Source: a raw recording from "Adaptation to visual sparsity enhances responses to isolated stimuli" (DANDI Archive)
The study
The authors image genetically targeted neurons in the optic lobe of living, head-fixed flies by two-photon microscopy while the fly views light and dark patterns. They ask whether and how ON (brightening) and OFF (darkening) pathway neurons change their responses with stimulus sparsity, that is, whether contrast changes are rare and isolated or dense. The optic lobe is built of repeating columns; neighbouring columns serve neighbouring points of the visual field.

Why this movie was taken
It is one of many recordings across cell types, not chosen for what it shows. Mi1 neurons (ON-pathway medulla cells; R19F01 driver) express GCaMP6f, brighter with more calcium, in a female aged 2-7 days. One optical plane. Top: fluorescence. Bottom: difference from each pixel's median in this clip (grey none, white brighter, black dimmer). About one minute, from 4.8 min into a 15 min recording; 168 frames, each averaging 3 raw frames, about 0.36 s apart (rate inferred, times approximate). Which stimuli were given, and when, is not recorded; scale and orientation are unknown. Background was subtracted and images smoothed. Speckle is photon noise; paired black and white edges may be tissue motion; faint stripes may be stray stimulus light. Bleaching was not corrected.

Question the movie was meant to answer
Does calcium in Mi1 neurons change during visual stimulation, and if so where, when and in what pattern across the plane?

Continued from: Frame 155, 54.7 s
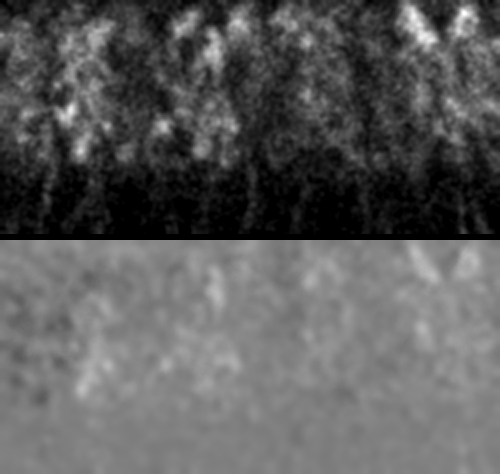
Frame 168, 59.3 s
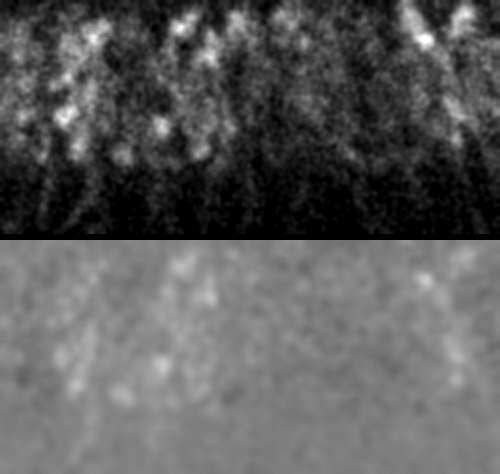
The column between the central Mi1 tufts stays excited to the end of the clip, while the outermost column at the end active at 10.7 s leaves a short suppression. The outermost column remains 15-25% below the rest of the plane through 56.1 s, supporting real inhibition over noise, and returns to its median at 56.4 s. The central column's patches are above median along much of its depth from 55.4 s onward, and 15-35% above the plane for almost the whole interval, so local brightening, relieving inhibition of Mi1, probably persists or recurs there.

Two broad pulses ride on this. At 56.8 s nearly all columns, including the outermost column, its neighbour and the curved-neurite tuft, brighten by about a third for one frame, and at 58.2 s by about a quarter. The cell-body fibres brighten each time, and between pulses the end columns are back near or slightly below median, so focus or brightness changes probably explain most of both; a brief response to brightening in the outermost column is possible.

The first central tuft joins the central column from 58.2 s and holds through 59.3 s. Modest excess also remains in a strand near the earlier-active end and in the curved-neurite column's fibre-side patches; some of that last pattern may be a tissue shift, since fibres stand out there too.

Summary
Mi1 cells sample visual space column by column. From other work, brightening makes L1 release less glutamate, and glutamatergic and GABAergic inhibition together shape Mi1's ON response [PMC6845231]; Mi1 then depolarizes and probably excites T4. Here, calcium moved both ways from each column's median. One central-to-opposite-side column began strongly active across two arbors and a neurite, then quieted by 3.9 s. Central tufts were low around 7-8.5 s; excitation visited one end at 10.7 s and the opposite half at 14.6 and 16.7 s. The column beside the outermost one was low at 18.8-20.2 s and again from about 23.4 s to 35 s, apart from a release near 30.2 s, typically 20-30% below the rest of the plane. It was above median from 35.5 s while the opposite half dipped. One central tuft flashed at 28.8 s, and another stayed raised from 39.1 to 46.9 s. Local brightening and darkening probably drove much of this, but stimulus timing is unknown. The tissue left its usual plane at 0-1.4 s and 31.6-33.4 s, so dark columns there are mostly displaced arbors. Many rapid plane-wide dips and pulses, including those at 29.1, 46.5, 52.2, 53.6 and 56.8 s, were shared by the cell-body fibres and are probably largely focus or brightness changes.

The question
The movie answers this partly. Mi1 calcium clearly changes, in separate columns, often along much of their depth, and neighbours can differ in sign and timing. The best evidence exceeds the shared change: at 28.8 s one central tuft is about 80% above median while the plane dims, and at 30.2 s the outermost column is two thirds above median while central arbors are 20-30% below it. Bleaching or uniform stray light cannot explain this; the plane is in fact about a quarter brighter after 40 s than before, so early "below median" values are partly relative to later activity. Without stimulus records, the movie cannot show that the changes are visually evoked, separate ON from OFF or surround effects, or test sparsity.

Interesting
1. One column stayed low for about 12 s, interrupted once, then rose. The deficit relative to its neighbours is convincing outside the out-of-plane interval; its cause is not. In other work Mi1's response to a 5 s bright flash decays to a plateau within 2 s [PMC6845231], so repeated darkening may be more likely than one long dark step. Present local dark steps of varied duration, record voltage and glutamate and GABA input, and silence L1.

2. The outermost column and its neighbour often carried opposite signals. Excitation of the outermost came first around 30-31 s, but overlapped the neighbour's loss around 17-18 s, and the joint drop at 23.4 s was mostly plane-wide, so there is no consistent order. Opposite contrast at adjacent points or lateral inhibition could explain it; confidence is low. Stimulate each visual point alone and in pairs, then block candidate inhibitory inputs.

3. Arbors within a column mostly changed together, but at 36.6-36.9 s one middle-depth arbor gained more calcium than its tuft. Local synaptic modulation or calcium handling could explain this, but overlapping cells and focus shifts are serious alternatives, so confidence is low. Label single Mi1 cells, image in volume with a calcium-insensitive marker, and compare voltage with calcium by layer.

